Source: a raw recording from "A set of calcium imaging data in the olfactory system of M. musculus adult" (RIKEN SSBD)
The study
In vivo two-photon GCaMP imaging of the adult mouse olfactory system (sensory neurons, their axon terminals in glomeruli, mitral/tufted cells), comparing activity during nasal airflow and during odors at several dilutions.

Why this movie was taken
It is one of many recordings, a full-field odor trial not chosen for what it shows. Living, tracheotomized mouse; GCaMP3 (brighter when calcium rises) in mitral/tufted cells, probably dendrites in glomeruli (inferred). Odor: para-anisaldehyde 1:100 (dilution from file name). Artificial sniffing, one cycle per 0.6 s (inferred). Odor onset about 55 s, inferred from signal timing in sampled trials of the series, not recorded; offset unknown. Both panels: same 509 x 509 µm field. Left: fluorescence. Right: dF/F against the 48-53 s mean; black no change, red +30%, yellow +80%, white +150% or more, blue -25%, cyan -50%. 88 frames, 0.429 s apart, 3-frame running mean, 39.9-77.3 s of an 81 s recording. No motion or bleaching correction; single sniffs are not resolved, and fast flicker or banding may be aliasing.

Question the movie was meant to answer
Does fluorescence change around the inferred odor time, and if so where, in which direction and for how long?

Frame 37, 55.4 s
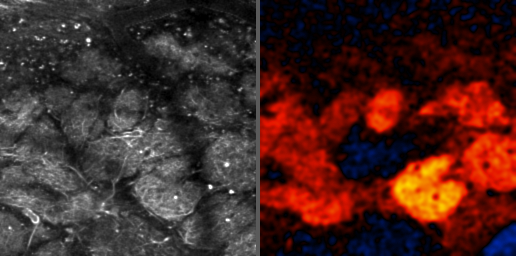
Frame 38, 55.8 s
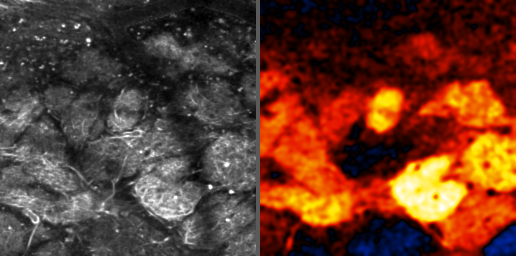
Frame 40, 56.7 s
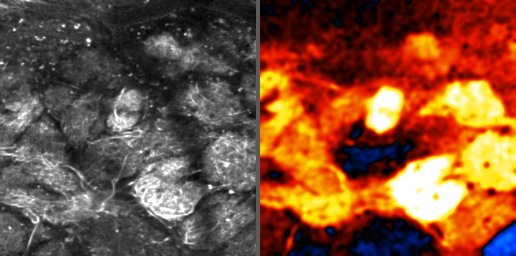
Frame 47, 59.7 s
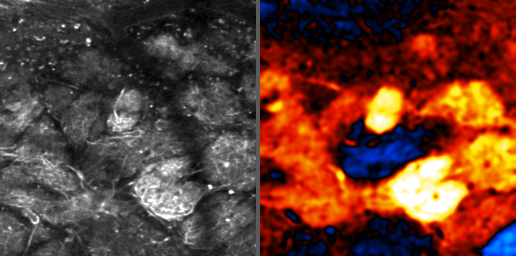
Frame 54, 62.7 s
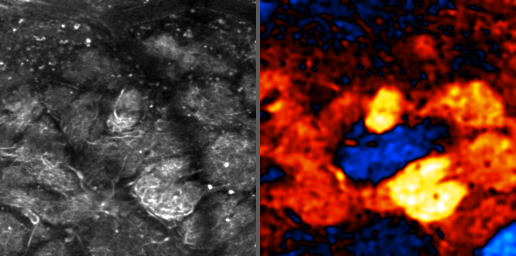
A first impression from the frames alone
Suppression follows the glomeruli that airflow already drove, and their pulses flatten. Seen: before odor, these two territories pulsed by several percent. During odor they sank to about 32% and 20% below reference and their pulses shrank to roughly a third. The leader hardly pulsed to airflow, yet carried ripples during odor. My notes say two repeat trials agree. Known: airflow alone can drive sensory neurons, and suppressed mitral/tufted dendrites have been linked to reduced glutamate input (PMC8059884). Inference: odor may remove airflow-driven excitation, for example by reducing receptor or sensory-axon drive. Active inhibition of the dendrites then need not be the main cause.

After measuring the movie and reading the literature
Odor dims two glomeruli that pulse with airflow
In one mouse's olfactory bulb, two patches of output-cell dendrites that pulsed with each artificial sniff of plain air dimmed and pulsed about a third as much when an anise-like odor arrived, in three of three trials, but a third patch that pulsed about as strongly kept pulsing and did not dim overall.

Mitral and tufted cells gather input in glomeruli, and here artificial sniffs of odorless air already make some territories rise and fall. The first reader saw that two territories that dim during para-anisaldehyde pulsed beforehand, and proposed that odor removes airflow-driven excitation. The tests that this cause needs (airflow off, sensory-terminal or glutamate imaging, GABA block, other odors) cannot be run here.

The pixels bear out what was seen, in three of three trials. The corner falls 31, 27 and 23% and the centre about 15%, deeper in its core. Both pulse before odor at the frequency to which a 0.6 s sniff should alias. During odor their pulses shrink to about 0.35 and then return; the gray panel gives the same ratios. Corrected for the running mean, pre-odor amplitude is about 15-17%, not several percent. The strongest responder goes from about 1% to about 28%.

Could processing have made this? Motion and saturation are excluded. The running mean attenuates the rhythm fivefold, but other territories keep their frequency and pulses through the same filter. All times are in an excerpt with no stimulus record.

The rule does not follow. A third territory at upper right pulses as strongly in the gray panel, keeps about 80% of its pulse, and is excited at onset, then near baseline. Of 34 strongly pulsing tiles, 14 dim and 10 brighten; over the full field the correlation is not significant. In the other direction, 14 of 16 dimmed tiles pulse strongly, more than any spatial shift of the map gives, yet a weakly pulsing bottom territory also dims slightly. The effective sample is two of three territories, one mouse, one odor.

Mechanism is untested. Inhibition and lost input would both flatten pulses. The corner sinks below its own between-sniff trough, the centre close to its trough; slow GCaMP3 makes both compatible with either account. Glutamate imaging links suppression to reduced excitation (PMC8059884), while a drug study found it survives block of presynaptic inhibition and inferred feedforward inhibition (PMC8578712). Decreases are also easier to see where baseline activity is high (PMC6597857). A phase advance during odor leaves altered airflow possible.

The probable source, Iwata 2017, could not be read; citing papers say it reports airflow responses. Nearest opened is PMC8059884. What is left is a repeatable, reversible loss of sniff-locked modulation in two suppressed territories, with an equally sniff-locked neighbor spared: a new case of a known kind.

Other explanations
Probabilities for 1, 2, 4 and 5 are as main cause and are judgment, not measurement.
1. Less airflow-driven sensory input (first reader's view). For: pulses and mean fall together; PMC8059884 found mitral/tufted suppression usually with reduced glutamate. Against: an equally sniff-locked territory hardly loses its pulse (though receptor-specific action would allow that); nothing presynaptic was imaged. 0.4.
2. Inhibition inside the bulb, of the dendrites or of external tufted drive. For: PMC8578712 reports suppressive mitral/tufted calcium responses that persist under GABA-B block and vanish with glutamate-receptor block, and infers feedforward inhibition; neighbors here are strongly excited. Against: glutamate block also removes ongoing excitation, so that test is not decisive; no inhibition was measured here. 0.45.
3. Floor or selection effect: only glomeruli with ongoing activity can visibly dim. For: brightness correlates with pulsing (rho 0.41). Against as the whole story: partial correlation of pulse and late response given brightness is -0.38 (lower field), and weaker pulsers L1, R2 and LL fall 5-8% below reference after odor. It can coexist with 1 or 2; probability that it contributes 0.7.
4. Optical or processing artefact (motion, focus, bleaching, vessel dilation, colour scaling, running mean). Below 0.05. The running mean strongly attenuates this rhythm and its gain would change with sniff frequency, but excited territories keep the same alias, 0.283-0.285, during odor, and upper right keeps its pulse through the same filter.
5. Altered nasal airflow at odor switching. Pulse timing advances about 25-60 degrees during odor in most pulsing territories, so a change in sniff mechanics cannot be excluded. Upper right keeping its pulse argues against a global loss of flow. 0.07.

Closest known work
Nearest opened: PMC8059884 (passages). Mitral/tufted suppression is usually accompanied by glutamate falling below baseline; sensory adaptation, receptor inhibition or lost external-tufted drive are offered. Same: suppressed glomerular dendrites. Differs: measures glutamate; passages read do not rank suppression by clean-air pulse size. Left as new here: only the measured, reversible loss of sniff-locked modulation in two suppressed territories beside an equally sniff-locked one that is spared.
PMC8578712 (passages): suppressive calcium responses survive GABA-B block, abolished by APV+NBQX; read as feedforward inhibition. Opposes the first reader's preference.
PMC6597857 (passages): seeing suppression depends on baseline activity; clean-air inhalation can excite or suppress.
PMC13116878 (passages): stable basal glomerular map partly from airflow, said to permit graded odor decreases; no sniff-pulse versus suppression test in passages read.
PMC7378796 (passages): sniff-locking of sensory and output neurons.
PMC7335155 (passages): odor antagonism in sensory neurons, tested on mixtures.
PMC11908152 (abstract opening only): model of intra- and interglomerular inhibition.
Iwata 2017 and Inagaki 2020: known only through citations.

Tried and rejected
Motion as source of pulses: pre-odor shift SD 0.03 px or less. Random flicker: predicted alias and second-harmonic alias appear. Banding as a display fault: row-time correction aligns the territories, but the sign of correction was chosen by which one aligned them. Colour decoding: gray panel gives the same flattening ratios. Frequency shift under the running mean: excited and upper-right territories keep the alias, so not supported; corner and central peaks wander more (0.279-0.289) because their odor pulses are small. Universal rule that strong pulsing predicts dimming: rejected. Necessity of strong pulsing: weakened by the bottom-middle territory. Central residual as pure spill-over from the leader: not supported, phase leads by about 60 degrees in 3 of 3 trials; spill from a mixture of neighbors not excluded. Plain SD as pulse measure: replaced by alias-frequency amplitude.

